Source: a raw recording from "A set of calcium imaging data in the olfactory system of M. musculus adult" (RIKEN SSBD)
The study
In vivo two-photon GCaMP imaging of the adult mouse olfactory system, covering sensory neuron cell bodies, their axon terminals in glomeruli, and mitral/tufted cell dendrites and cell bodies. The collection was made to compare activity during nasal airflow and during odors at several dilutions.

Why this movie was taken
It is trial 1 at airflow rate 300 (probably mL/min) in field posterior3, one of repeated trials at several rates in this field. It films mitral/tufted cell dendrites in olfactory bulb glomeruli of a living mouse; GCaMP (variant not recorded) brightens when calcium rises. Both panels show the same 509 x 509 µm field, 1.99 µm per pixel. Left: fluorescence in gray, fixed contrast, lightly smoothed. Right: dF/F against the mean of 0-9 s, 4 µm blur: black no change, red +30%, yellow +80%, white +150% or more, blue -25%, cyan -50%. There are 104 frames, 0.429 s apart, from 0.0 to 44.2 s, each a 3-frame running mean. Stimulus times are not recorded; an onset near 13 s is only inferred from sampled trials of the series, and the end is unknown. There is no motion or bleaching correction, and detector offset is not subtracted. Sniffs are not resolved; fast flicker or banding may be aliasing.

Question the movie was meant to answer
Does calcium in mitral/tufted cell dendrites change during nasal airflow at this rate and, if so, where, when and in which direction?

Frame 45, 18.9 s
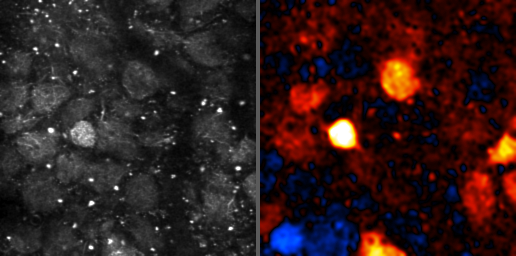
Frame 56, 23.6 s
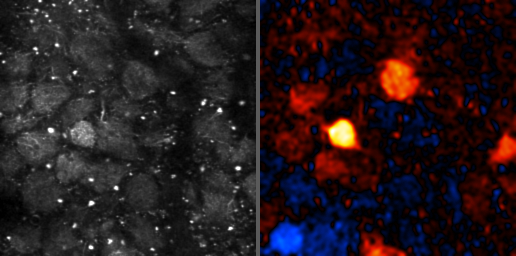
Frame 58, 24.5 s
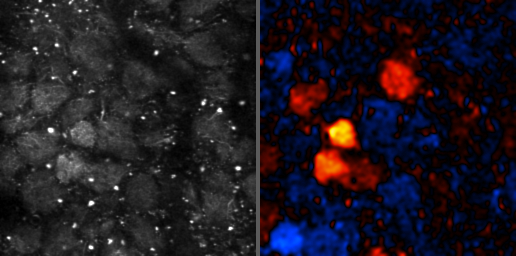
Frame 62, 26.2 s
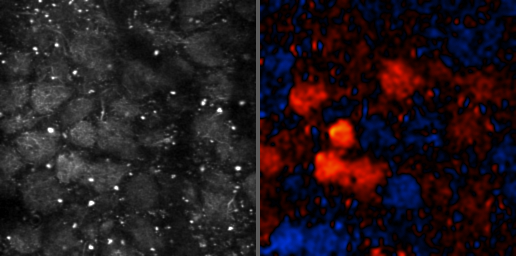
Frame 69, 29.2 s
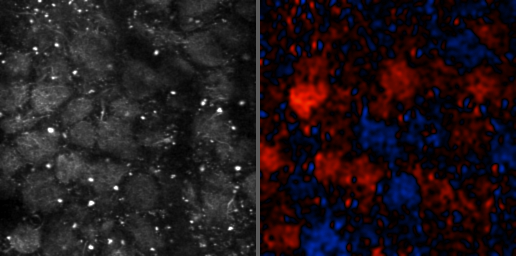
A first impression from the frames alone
Candidate airflow-off glomerulus: one tuft switches on as driven tufts switch off, and its neighbour follows more slowly. Seen: the left tuft stays near baseline through most of the inferred airflow, rises to nearly 20% at 23.6 s and to about 46% at 24.5 s across its whole domain while the adjacent small tuft falls. The right tuft climbs later and more gradually, refills near 28 s and peaks again near 31 s. My notes say the left tuft rises at about this time in repeats and in a rate-50 trial. Inference: the left tuft may receive a real offset input, such as sensory neurons sensitive to falling pressure or a change in breathing. The slower right tuft looks more like release from inhibition. An off response to airflow, as opposed to odour, is not covered by the background.

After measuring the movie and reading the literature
One smell-bulb tuft brightens when airflow apparently stops
In a mouse's olfactory bulb, one tuft of nerve-cell branches responds little while air is blown through the nose but brightens strongly about ten seconds after the flow response begins, when the air seems to stop, in all six recordings checked; the cause is untested.

The decisive tests, varied flow duration, recorded breathing and sensory-axon imaging, cannot be run on these files. What follows is a repeatable event with an untested cause.

Blowing air through the nose excites most tufts in this field at about 13.5 s. Some adapt in seconds; the small bright tuft left of centre stays high until about 23.5 s. The tuft just below it sits near +5% through the flow, then climbs to 58% within a few frames as its neighbour falls. The largest sham step is 7%. Drift is slow and under a pixel, and the running mean can shift the start by only one frame.

It repeats in six of six trials (four at rate 300, one at 200, one at 50), with half-rise at 23.84-23.95 s, about 10 s after the driven onset. At 200-300 only 1-6 of 256 tiles rise by more than 20%, in this tuft and its border and, in four of five movies, a left-edge tuft. Its own onset response is uncertain: one haze correction removes it, another leaves 8-22%, and 26-32% at rate 50. I therefore call it OFF-preferring, not OFF-only.

The evidence against simple release from the driven neighbours is one trial. At rate 50 those neighbours had mostly adapted, yet the step was the largest of the six (71%); at 200-300 its size is unrelated to the small tuft's drop. But that same trial also tells against my reading: the tuft dips about 10% during flow, starts rising early, and 29 of 256 tiles rise. Inhibition from unseen cells, or a change in breathing, could do that. The response is not smaller at low flow, which gives no support to a graded pressure signal, though 50 and 200 are single trials. Return of odour after clean air also remains open.

The right tuft has its own onset response and a slower, fluctuating rise. A clear lag appears in three of six trials and none at rate 50. It is above baseline during flow at 200-300, so release from inhibition is not supported there.

Flow end is inferred from the common fall of driven tufts, which rate 50 lacks; a response timed from onset is not excluded.

The nearest paper opened, PMC3578271, finds odour OFF responses in 2% of 91 responding glomerular regions. What is left as new is an OFF response to airflow in mitral/tufted dendrites, in one glomerulus of one field. The probable source, Iwata et al. 2017, could not be opened and may show it.

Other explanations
1. Release from inhibition (about 20%). For: simultaneous with the fall of driven tufts in 5 of 6; tuft dips to about -10% at rate 50. Against: at rate 50 (1 of 6) the small and upper tufts drop only 15 and 3 points (160 and 73 typical), yet the step is the largest, 71%; across trials the small tuft's drop and the step correlate at -0.77 overall (driven by that one trial) and -0.03 at 200-300. Inhibition from cells not imaged stays possible.

2. Return of room or trace odour after clean air (about 20%). For: tuft-specific and transient. Air content not recorded.

3. Falling pressure sensed by sensory neurons (about 15%). For: prompt. Against: the response is not smaller at low flow: 45-67% at 300, about 63% at 200, about 80% at 50 by ring subtraction. Single trials at 50 and 200; saturation or drift in state across trials could hide scaling.

4. Change in breathing or state (about 20% as sole cause). For: at rate 50, 29 of 256 tiles rise and the field mean goes from -3 to +11%. Against: at 200-300 only 1-6 tiles rise.

5. Fixed delay from onset, unrelated to flow end (about 5%). Not separable here.

6. Right tuft as release from inhibition: not supported. It sits +7 to +13% during flow at 200-300, though -1% at rate 50.

7. Optical or processing artefact (<2%).

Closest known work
PMC3578271 (opened): nearest. In mouse bulb, 2% of 91 responding glomerular regions give OFF calcium responses to odour; OFF latency in a cell followed stimulus length. Same: transient OFF rise in one glomerulus. Differs: odour, mixed cells loaded with dye. Left as new: the stimulus is airflow, the signal is in mitral/tufted dendrites, and it recurs at three flow rates.
PMC6397952 (opened): mitral/tufted cells selective for falling odour concentration at constant total airflow. Differs: spikes, odour.
PMC6597857 (opened): clean-air inhalation excites or suppresses some tufted cells; small post-odour transients put down to incomplete clearance.
PMC8059884 (opened): diverse glomerular glutamate dynamics; little evidence for lateral suppression.
PMC3027679 (opened): imposed flow modulates rat mitral/tufted firing without odour.
PMC13116878 (opened): about half of glomeruli's sensory axons respond to airflow, citing Iwata 2017.
PMC7378796 (opened): sniff locking.
For the last five only passages were read, none with an airflow-off class. PMC4299258: not openable.

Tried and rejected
- Drift, duplicates, saturation: not the cause.
- Running mean: spreads a step over three frames and can advance its start by one frame; cannot create a 34-71% step. Single-plane movie, no projection or trial average; the all-trial maps were used only for display and counts. The 4 um blur could mix the border, not the tuft centre.
- Sham steps: at most 8.4%. Tile sham >20%: 0-1 of 256.
- "OFF-only" and "same size at every rate": withdrawn, they depend on how haze is subtracted.
- "Not below baseline during flow": true at 200-300, false at rate 50.
- Right-tuft lag: noisy per trial, absent at rate 50.
- "Refill near 28 s, peak near 31 s": seen here; peak times vary across trials.

